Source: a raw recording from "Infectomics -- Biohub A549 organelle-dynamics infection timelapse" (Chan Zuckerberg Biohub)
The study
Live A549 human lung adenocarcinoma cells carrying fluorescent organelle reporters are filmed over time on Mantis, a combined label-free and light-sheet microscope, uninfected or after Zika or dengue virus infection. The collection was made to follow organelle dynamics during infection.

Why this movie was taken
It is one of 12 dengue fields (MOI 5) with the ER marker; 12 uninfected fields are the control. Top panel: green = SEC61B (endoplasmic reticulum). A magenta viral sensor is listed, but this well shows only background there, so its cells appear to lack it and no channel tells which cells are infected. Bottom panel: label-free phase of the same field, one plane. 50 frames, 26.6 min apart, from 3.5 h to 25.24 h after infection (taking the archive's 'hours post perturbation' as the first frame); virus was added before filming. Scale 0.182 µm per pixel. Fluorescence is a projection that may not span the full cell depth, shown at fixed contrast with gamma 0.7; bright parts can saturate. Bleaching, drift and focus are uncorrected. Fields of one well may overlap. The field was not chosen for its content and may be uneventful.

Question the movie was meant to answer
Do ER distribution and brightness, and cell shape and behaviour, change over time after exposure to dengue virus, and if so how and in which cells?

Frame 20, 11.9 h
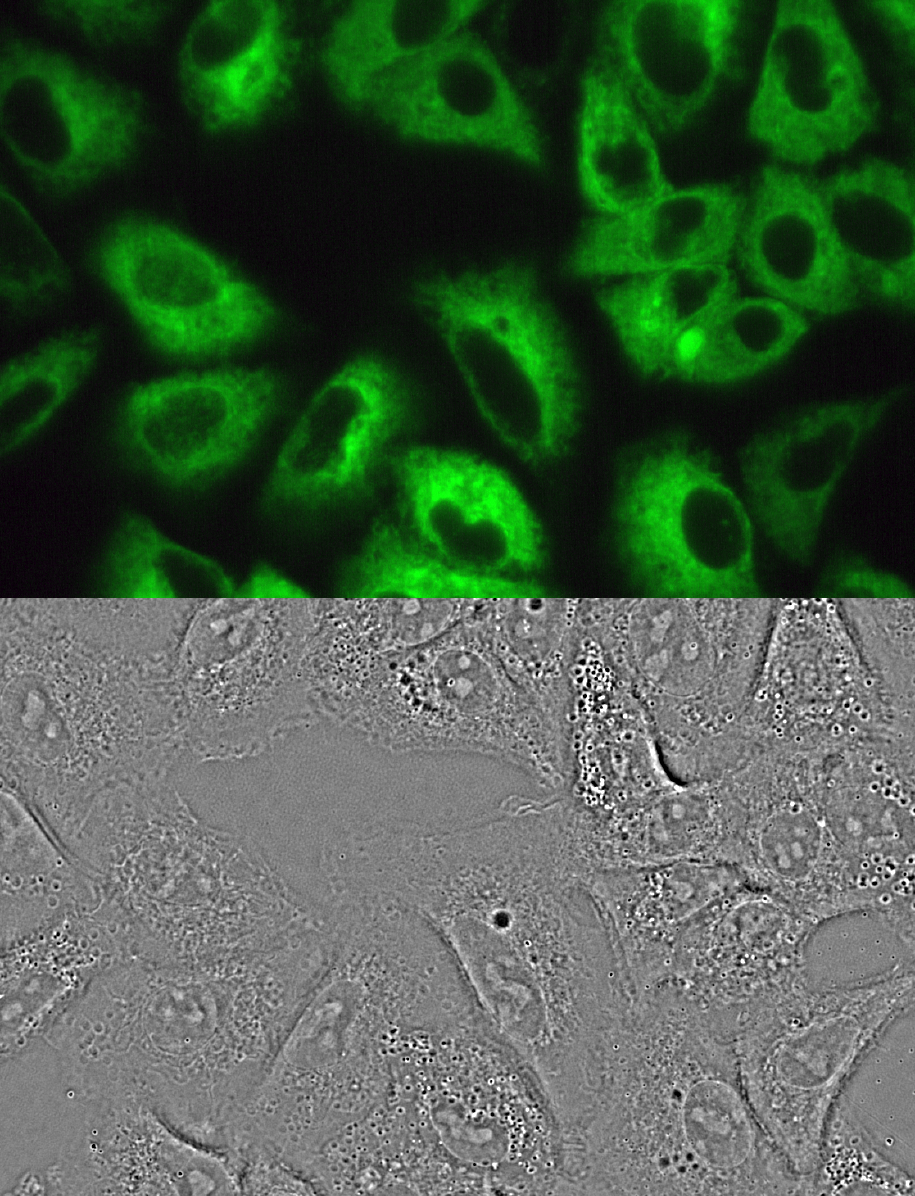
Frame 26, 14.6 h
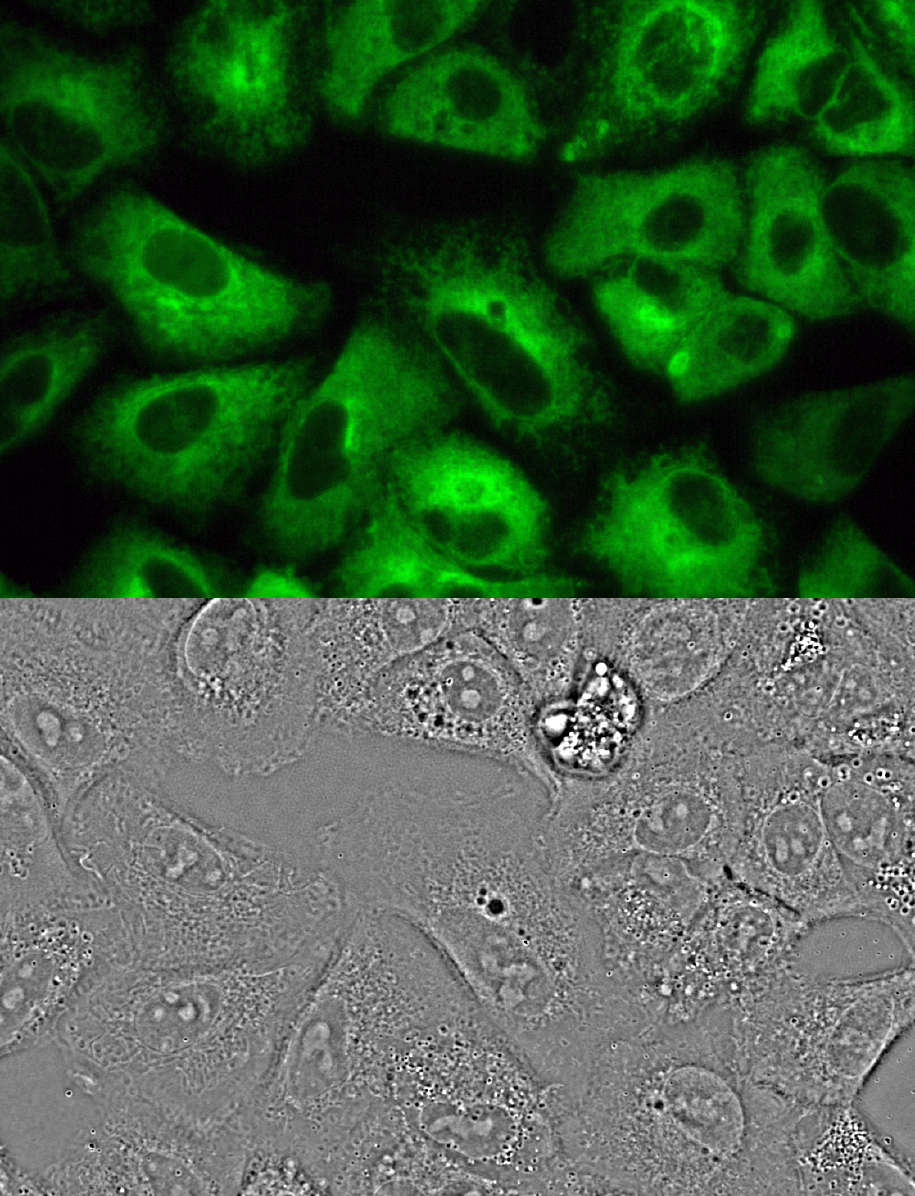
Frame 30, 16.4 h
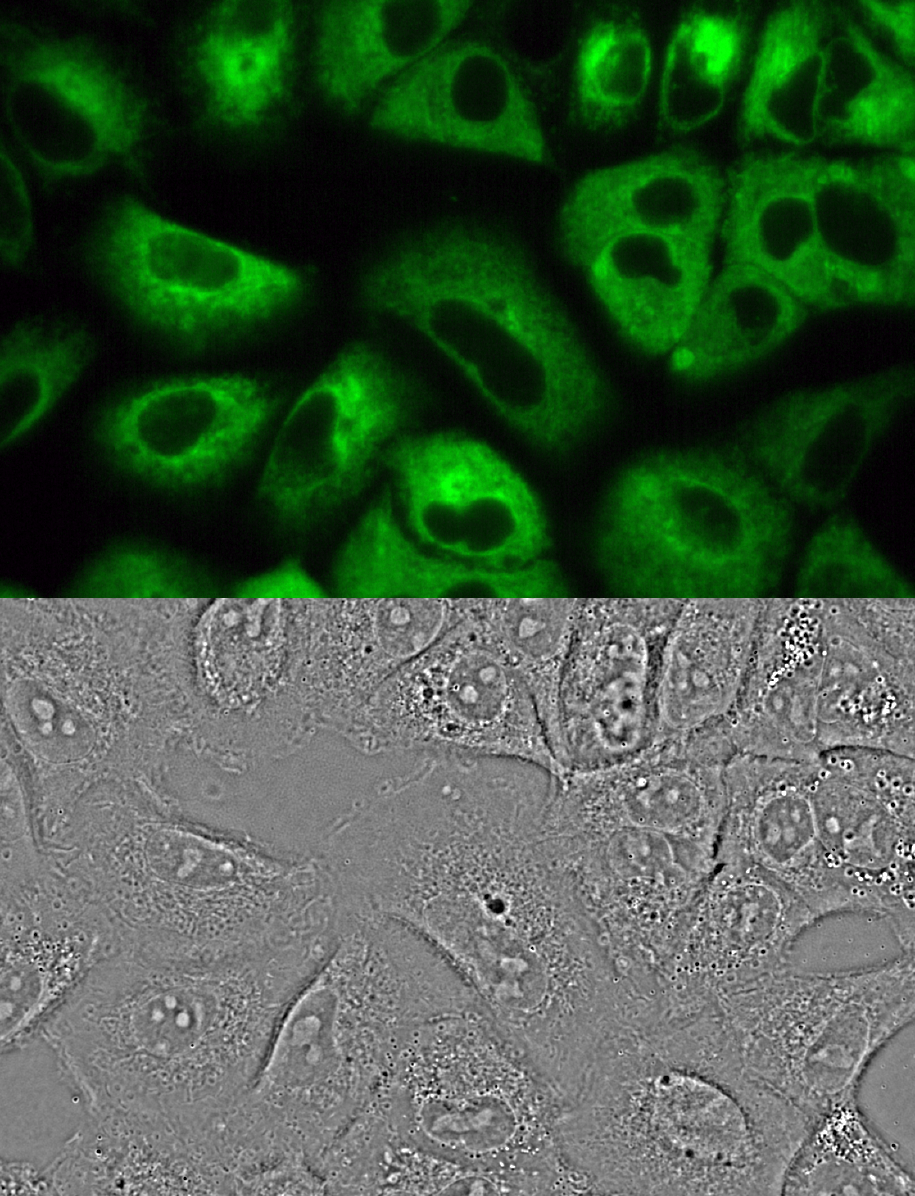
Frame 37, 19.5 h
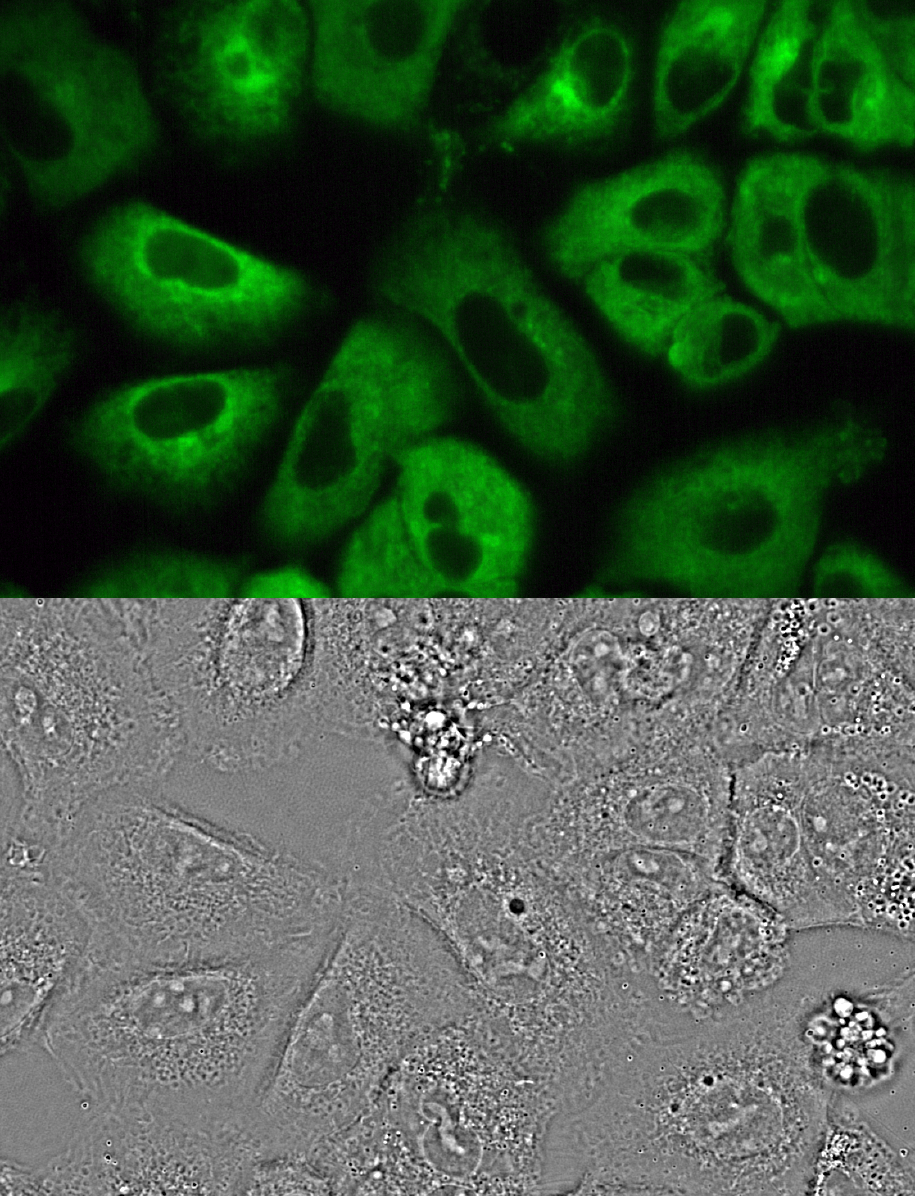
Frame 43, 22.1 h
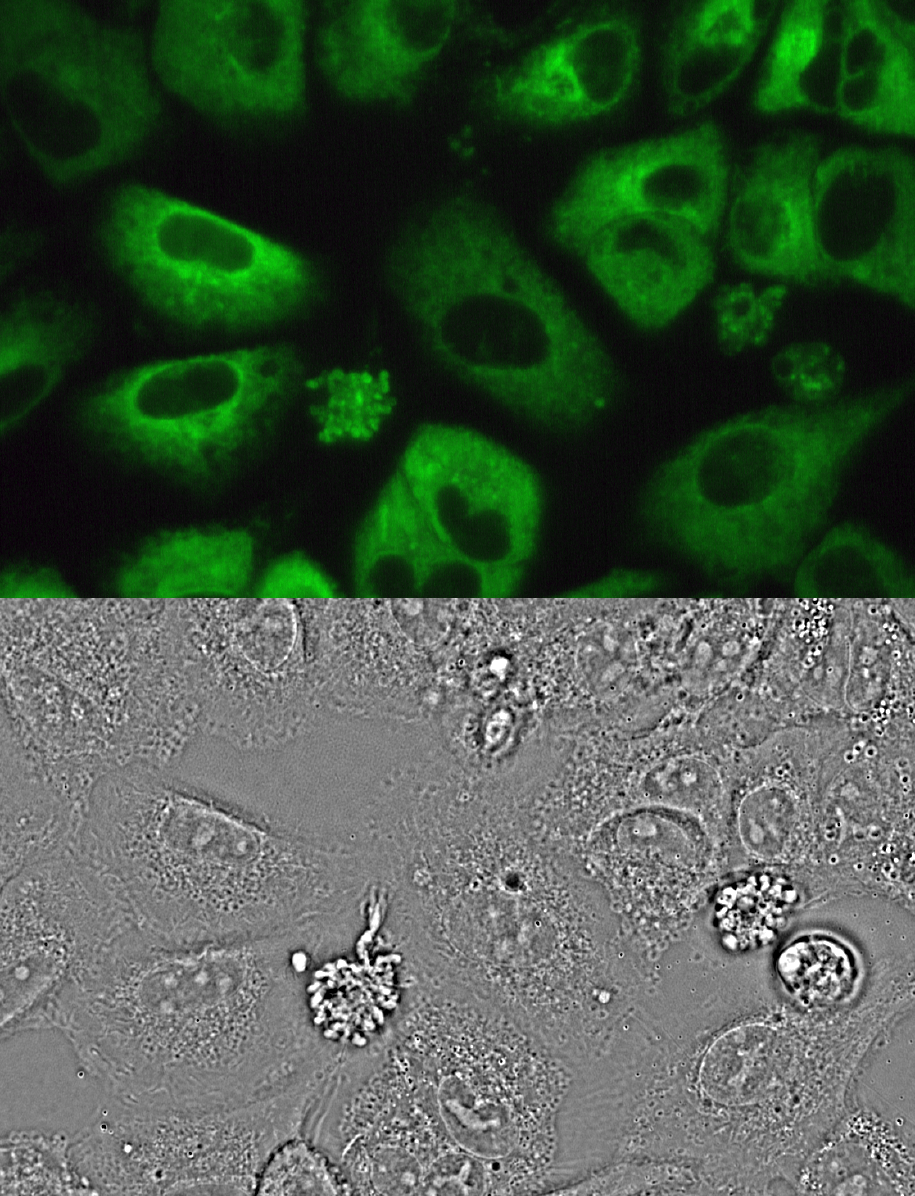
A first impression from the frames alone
Compact SEC61B-dense ER bodies form, move and dissolve within hours. Seen: one daughter gains a compact bright body at 10.6 h, facing its sister. It fades near 17.5 h and returns by 19.5 h. In the lower cell, a diffuse juxtanuclear ER concentration evens out by 17.7 h. Compact bodies then appear beneath the nucleus (18.1 h), at its lower right (19.0 h) and on its opposite upper-left side (19.9-21.2 h), fade, and recur at 23.5-25.2 h. Established: overexpressed ER membrane proteins can stack ER reversibly, and flaviviruses can build convoluted ER membranes. Inference: these are assemblies that exchange with the ER network, and dispersal of the diffuse cluster may feed compact-body formation. Their repeated dissolution is the unusual part.

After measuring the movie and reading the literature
ER clumps appear and vanish in dengue-exposed cells
In two lung cells followed closely after exposure to dengue virus, compact bright clumps of the endoplasmic reticulum (the cell's internal membrane network) appeared, disappeared and appeared again; similar clumps were seen in a second dengue well and, rarely and briefly, in uninfected cells, so a viral cause is likely but unproven.

What cannot be tested here comes first: whether the cells in this movie are infected, whether the bodies hold viral proteins, and whether they dissolve or move out of the projected depth.

Seen: both cells named in the finding (2 of 2) show compact SEC61B-dense bodies that disappear and are followed by others. A cell divides near 9.5 h, and by 10.6 h one daughter has a bright oval at the corner facing its sister. It lasts about 6 h, is absent for at least two frames, and a body is back by 19.5 h. This second body ends when the daughter collapses into blebs, so that ending is death. In the lower cell a broad juxtanuclear ER concentration evens out between frames 32 and 33. Bodies appear under the nucleus one frame later, are nearly gone at frame 37, appear at the opposite side from frame 38, fade and return weakly. Bodies stand 1.5-2.2 times above their surroundings.

Are they viral? Partly blind scoring gave 12, 10 and 1 strict crops in three dengue movies and 3, 1 and 0 in three controls from one well. Five of the 12 are one body series, and cells were not counted, so no rate can be given. One control hit is mitotic, two are doubtful and one is a convincing brief body: virus is not required. In the second dengue well, one group of cells had a nuclear sensor by frame 20 and bodies from frame 36, but almost all cells there become sensor-positive, which leaves little internal comparison. Dengue promotion is my best reading at about even odds; reporter-driven stacking is the main rival, helped by the lower cell's high brightness.

Thick cytoplasm is an unlikely source: phase was smoother inside the body in 19 of 22 measurable dengue calls. The difference was strong in only 5, reversed in 3, and present in 3 of 4 control calls, so it says nothing about virus.

The idea that the dispersed cluster feeds the bodies fails on timing in the daughter and in the second well, and dissolution within hours is not general: one body there persists to the last frame.

Live imaging of Zika already shows ER clusters that arise at many sites, move, merge and converge on the nucleus (PMC10754076), and live ER imaging of dengue cells is published (PMC9640912). What remains as new is disappearance and re-formation in two cells, not found in the passages read. The record has no paper. Z-stacks with dsRNA or NS3 staining and an endogenous tag would decide it.

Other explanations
1. Reporter-driven stacked ER (OSER-like), independent of virus: about 33%. For: a convincing body in an uninfected cell; the lower cell is very bright; reversible stacking is established knowledge. Against: the brightest control cells viewed do not show persistent interphase bodies, and moderately bright C4 cells do have bodies.
2. Stress, post-mitotic or pre-death ER condensation: about 12%. For: the daughter was born about 1 h before its body and later died. Against: the lower cell neither divides nor dies; C4 body-bearing cells live to the last frame.
3. Overlap, folds or thick edges in the projection: about 5%. For: many bodies lie at borders; 3 of 22 dengue bodies were no smoother in phase than their surroundings. Against: sharp ovals, some well inside cells.
4. Movement out of the imaged depth explains disappearance only: not excluded without z-stacks. The rest of the cell stays sharp in the gaps. Likewise, the C4 evening-out affects several neighbours within three frames, so a depth shift may contribute.

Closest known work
Nearest, PMC10754076 (opened, matched passages only): live SIM of ZIKV-infected cells with an mNeonGreen ER marker shows ER clusters arising at many sites, growing, merging, moving and converging near the nucleus from about 16 hpi; NS proteins suffice; DENV also replicates in perinuclear compartments. Same: ER-marker clusters, motion, merging, flavivirus. Differs: live series is ZIKV with net growth and convergence; here dengue-exposed A549, often peripheral, with disappearance and reappearance in two cells. Dissolution is not in the passages returned; the full text was not read. What is left as new is only that disappearance and re-formation.
PMC9640912 (opened, matched passages): live DENV-infected U2OS with ER reporter; nuclear sensor from about 8 hpi and rising ER intensity. Same: live DENV, ER and sensor. Differs: passages read report intensity, not compact bodies.
PMC7708840 (abstract only): ZIKV induces dense central tubular ER matrices.
PMC8430881 (title and abstract only): OSER structures are loose and highly dynamic; plant HMGR, no virus.

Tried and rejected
A check returned nothing. The second detector and the third at low threshold were far too permissive; dengue exceeded control in the strongest class of a check (161, 153, 166 against 34, 64, 45), but dying cells contribute, so this is not used. A low-phase-variance filter removed the known bodies and left similar counts in dengue and control (32, 10, 0 against 31, 15, 20), a result against the viral reading only if the filter had been valid. The final setting (contrast at least 1.4, phase SD under 50) found the known bodies. A whole-field fine-texture index did not separate dengue from control, so ER evening-out rests on images and one cell's area. Automatic tracking jumped to the sister at f23-28 and is not used there. Shuffled scoring was only partly blind, since I had seen some frames. Most rejected hits were nuclear-envelope folds, nuclear inclusions or diffuse ER.

